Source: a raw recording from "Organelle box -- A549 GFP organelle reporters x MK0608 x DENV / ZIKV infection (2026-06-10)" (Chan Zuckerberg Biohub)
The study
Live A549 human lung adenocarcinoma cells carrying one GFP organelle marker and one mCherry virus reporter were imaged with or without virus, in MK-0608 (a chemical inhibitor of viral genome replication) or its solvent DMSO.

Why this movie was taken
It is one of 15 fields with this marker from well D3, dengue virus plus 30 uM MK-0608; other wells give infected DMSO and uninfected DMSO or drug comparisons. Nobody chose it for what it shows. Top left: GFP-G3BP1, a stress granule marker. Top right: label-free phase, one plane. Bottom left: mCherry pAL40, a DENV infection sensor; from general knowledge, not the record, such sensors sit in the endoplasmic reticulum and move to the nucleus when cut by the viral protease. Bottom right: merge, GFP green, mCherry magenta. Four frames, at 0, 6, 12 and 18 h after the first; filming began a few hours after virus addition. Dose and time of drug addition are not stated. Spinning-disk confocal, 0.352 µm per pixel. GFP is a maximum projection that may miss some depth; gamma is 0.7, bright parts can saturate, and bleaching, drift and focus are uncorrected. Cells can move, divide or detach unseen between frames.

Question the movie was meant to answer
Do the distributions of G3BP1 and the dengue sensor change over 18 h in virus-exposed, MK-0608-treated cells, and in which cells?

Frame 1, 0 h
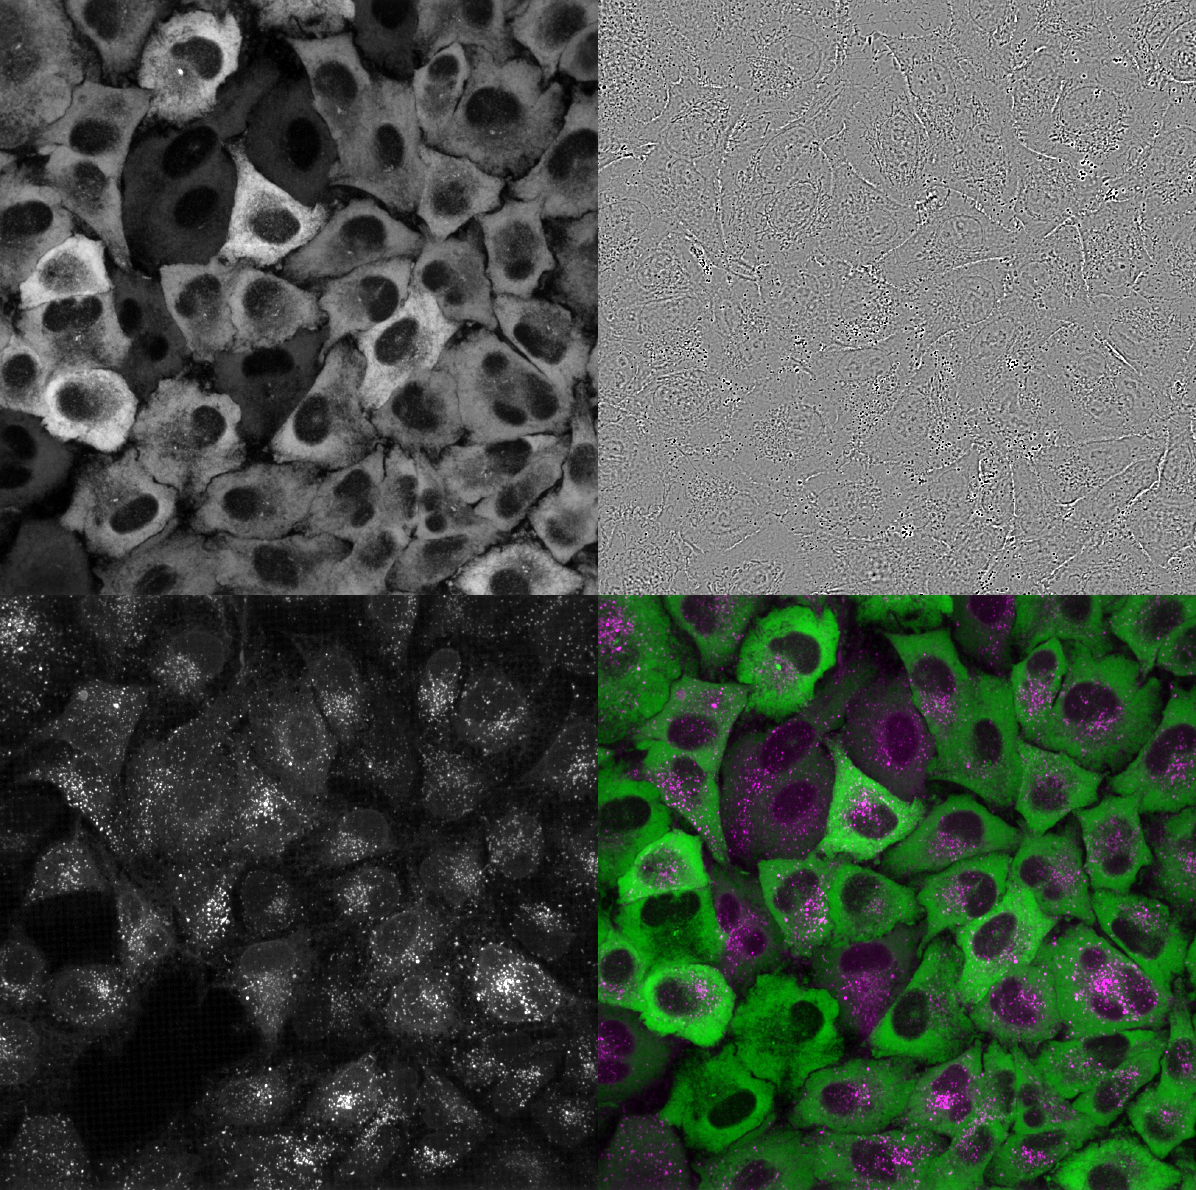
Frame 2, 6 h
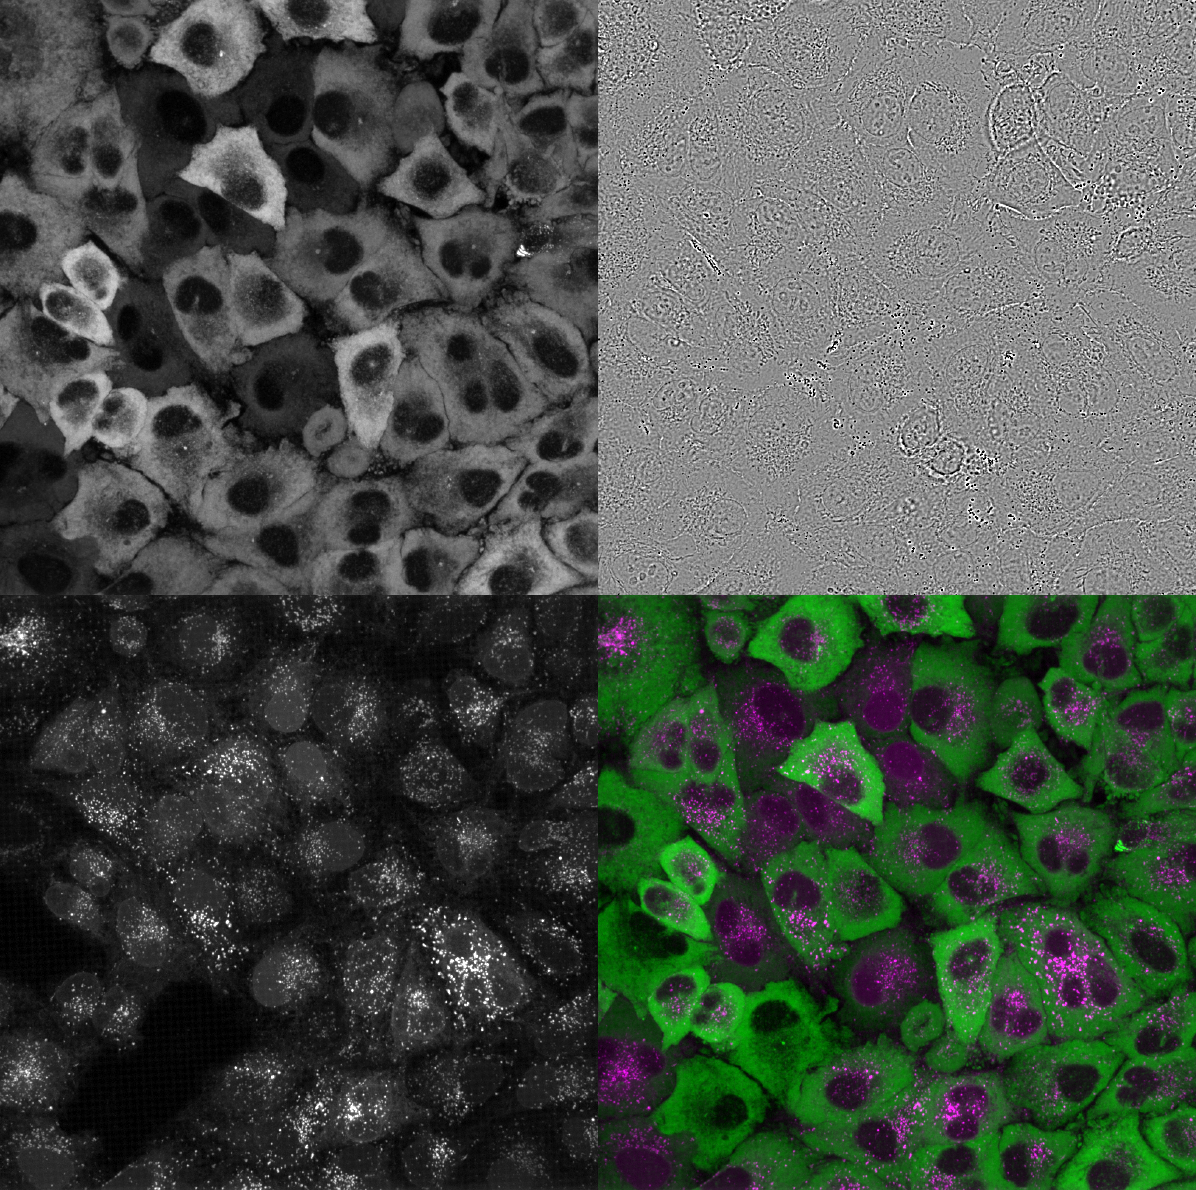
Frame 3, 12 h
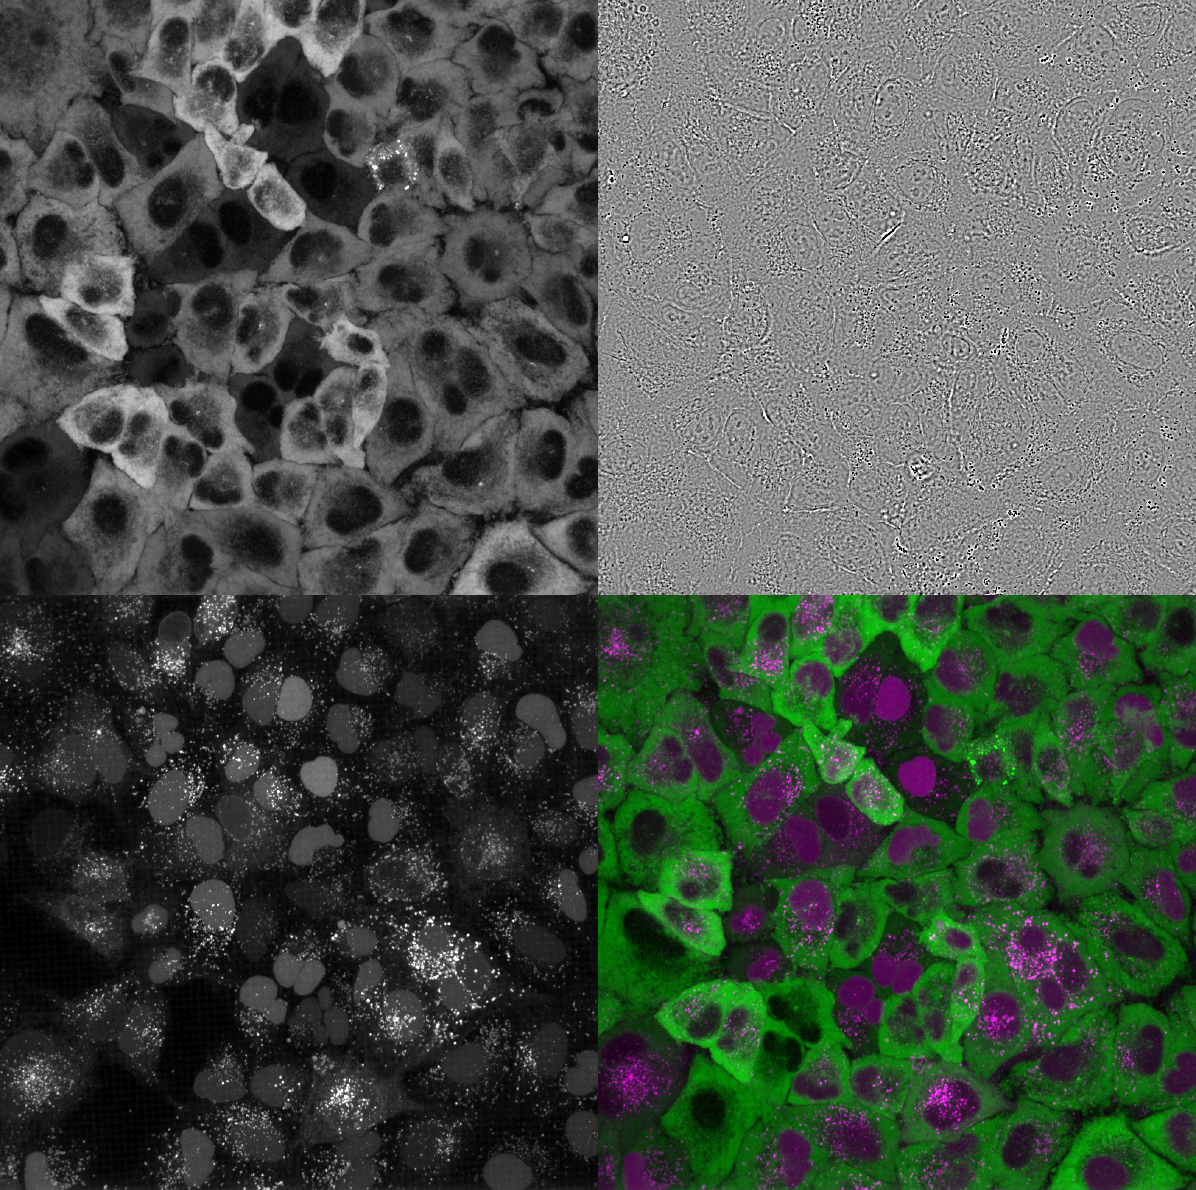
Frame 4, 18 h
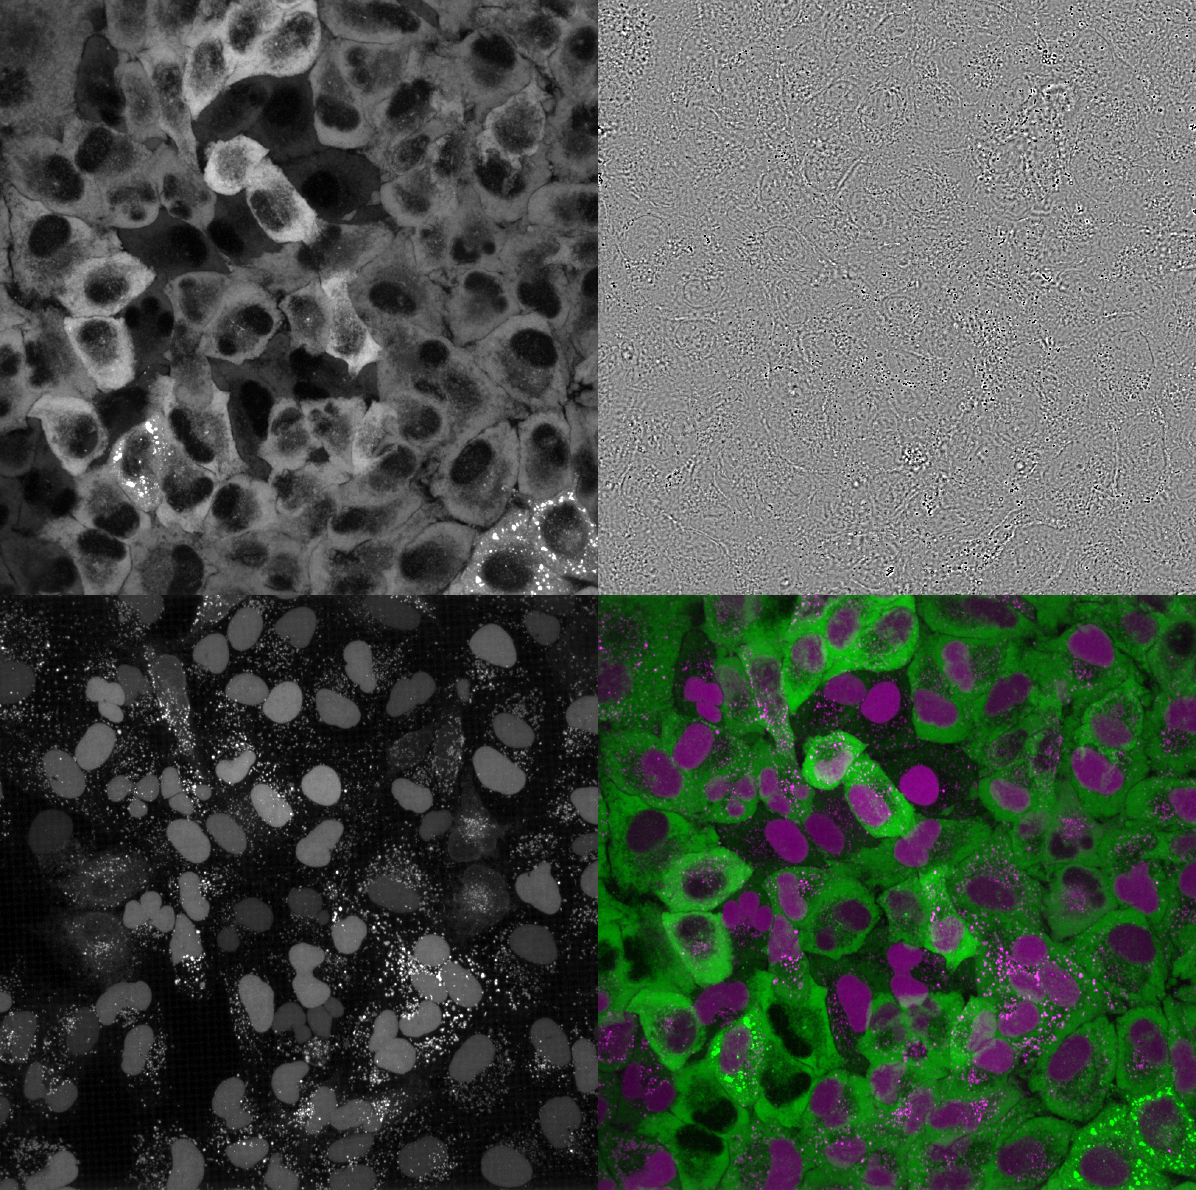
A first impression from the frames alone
Most cells switch to nuclear dengue sensor despite a replication inhibitor; the drug seems to delay the switch, not prevent it. Seen: nuclei at least twice as bright as their cytoplasm rise from about 4% to 12%, 55% and 87% at 0, 6, 12 and 18 h while cytoplasmic haze clears. Compared fields: uninfected fields stay at 2-8%, and infected vehicle fields reach about 90% by 12 h. Known: MK-0608 should block genome copying but not translation of incoming RNA. Inference: either protease translated from input genomes is enough to cut the sensor slowly, or inhibition is incomplete, for example because the nucleoside must first be phosphorylated or was added after replication began. The first option would mean the sensor reports entry and translation, not only replication.

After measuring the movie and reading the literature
Replication blocker slows but doesn't stop dengue sensor
In a dengue-exposed well given a drug meant to stop the virus copying its genome, 61 of 81 scored cells still had the infection sensor in the nucleus by 18 hours, about 5 to 11 hours behind the single infected well without the drug; the most likely reason, not tested here, is that this dose slows the virus without fully blocking it.

What the film cannot tell comes first: viral RNA, protease level, drug dose response and replicate wells are missing, so the cause of the change is inferred.

The change itself is clear. The dengue sensor, normally a cytoplasmic haze, is expected to enter the nucleus when the viral protease cuts it. In the drug-treated, virus-exposed field, scored cells with a nucleus more than twice as bright as nearby cytoplasm went from 0/50 and 0/41 at 0 and 6 h to 17/42 and 34/47 at 12 and 18 h, while cytoplasmic signal halved (images). A second field of that well reached 27/34. Two infected vehicle fields were faster: 27/55 at 6 h, 66/71 at 12 h. Uninfected fields gave 12/332 observations over all times. Percentages vary with the measure (72-86% at 18 h), but the order of conditions does not. Projection, saturation and repeated frames do not explain a change absent from uninfected fields shown identically.

Judged by median ratio, the drug well lagged by 7.2 h at 12 h and 9.6 h at 18 h (intervals 4.7-9.4 and 8.2-11.2), so slowing fits at least as well as a fixed delay. That the drug causes it is likely, not proved: each arm is one well, virus per cell is unknown, and the drug fields were more crowded at 6 h, though crowding did not predict switching within them.

Why switch at all? I favour incomplete inhibition (about 0.55) over translation of incoming genomes alone (about 0.25). The compound's reported EC50 is 5-15 uM, so 30 uM is only a few-fold higher (PMC4862633), and against Usutu virus even 50-100 uM was partial (PMC12737359). Input translation is typically early (PMC6609633; PMC7229856), while switching here comes late. Against me, 11 uM almost abolished Zika antigen in Vero cells; the estimated rise in cutting rate was not significant; and stable input-derived protease would also accumulate slowly.

The finding is mostly ordinary. Related sensors translocate from about 8-12 h (PMC9640912; PMC12336820). The nearest work shows a related nucleoside lowering a dengue-protease sensor in a graded way at 24 h (PMC5697845). What remains new is a per-cell imaging time course under MK-0608, which my searches did not find in print. Practically, the gap shrinks from 31/69 versus 66/71 at 12 h to 61/81 versus 67/73 at 18 h, so a late positive count understates the slowing.

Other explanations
1. Protease from incoming genomes alone cuts the sensor slowly. For: NS3 from input dengue RNA is detected under a polymerase inhibitor (PMC6609633); a near-linear rise fits; most cells shift. Against: most conversion falls after 6 h of filming, which began hours after virus addition, later than published input translation; suggestive only. Probability 0.25.
2. The slowing reflects less virus per cell or more crowding in well D3, not the drug. For: one well per arm; drug fields were more crowded at 6 h (median fourth-neighbour distance 101-105 px vs 121-130). Against: D3_11 had no more scored nuclei at 0 h (34) than C3 (36, 36) yet lags equally; within drug fields the ratio does not follow crowding (all p>0.05). Virus per cell is unmeasured. Probability 0.15.
3. Drug alters sensor expression or nuclear import. Against: uninfected drug field keeps normal level and ratio. Import of cleaved sensor under drug is untested. Probability 0.03.
4. Imaging or segmentation artefact. Projection can overlay cytoplasm on nuclei, which would dilute or blur the ratio, but it applies equally to uninfected fields that stay flat. Probability <0.01.
5. Death or division. Against: shifted nuclei lie in an intact interphase sheet. Selective cell loss cannot be excluded without tracking, but scored cells do not fall (50 to 47). Probability <0.02.

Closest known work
PMC5697845 (opened): nearest. A dengue-protease-released nuclear Cre sensor; 2'-C-methyladenosine (close relative of MK-0608) lowers the readout dose-dependently at 24 h, MOI 5. Same: a polymerase inhibitor gives graded reduction of a protease sensor. Differs, and what is left as new: imaging time course per cell, this compound, A549 cells, and the size of the lag.
PMC9640912 (opened): ER-anchored sensor; nuclear signal from about 8 h, half-maximum about 14 h post infection, none in mock. No antiviral treatment in the passages read.
PMC12336820 (opened): related sensors, onset about 8-12 h depending on cleavage site; no polymerase inhibitor in passages read.
PMC4862633 (opened): same drug; EC50 5-15 uM for flaviviruses including dengue; Zika potency retained when added up to about 10 h. No sensor.
PMC12737359 (opened): same drug, Usutu virus; 10-100 fold reduction at 50-100 uM.
PMC6609633 (opened): NS3 from incoming dengue RNA under NITD008 over 4 h; supports input translation.
PMC7229856 (opened): Zika reporter RNA signal begins to decline after 6 h.
PMC10889370 (opened): another nucleoside drug acts on a dengue replicon in one cell type but not another.

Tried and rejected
First segmentation included intercellular gaps and diluted fractions; replaced by size and contrast filters. A sensor-only bright-blob count did not separate conditions at 0 h because it picked up perinuclear signal; not used. Late acceleration of cutting as proof of replication: tested, increase not significant, and in vehicle the trend changes sign with assumptions; kept only as suggestive. Local crowding as cause: no correlation in drug fields; one vehicle frame (C3_5, 18 h) shows rho -0.48, p 0.004, uncorrected for 12 tests. G3BP1 level: no correlation in infected fields; weak negative in uninfected ones (down to -0.43, p 0.01), possibly bleed of geometry or expression. All cells slowly versus an escaping subset: drug 12 h and DMSO 6 h distributions are both broad, not discriminating. My earlier claims that 18 h 'nearly hides' the difference and that the lag is about 6 h were withdrawn.

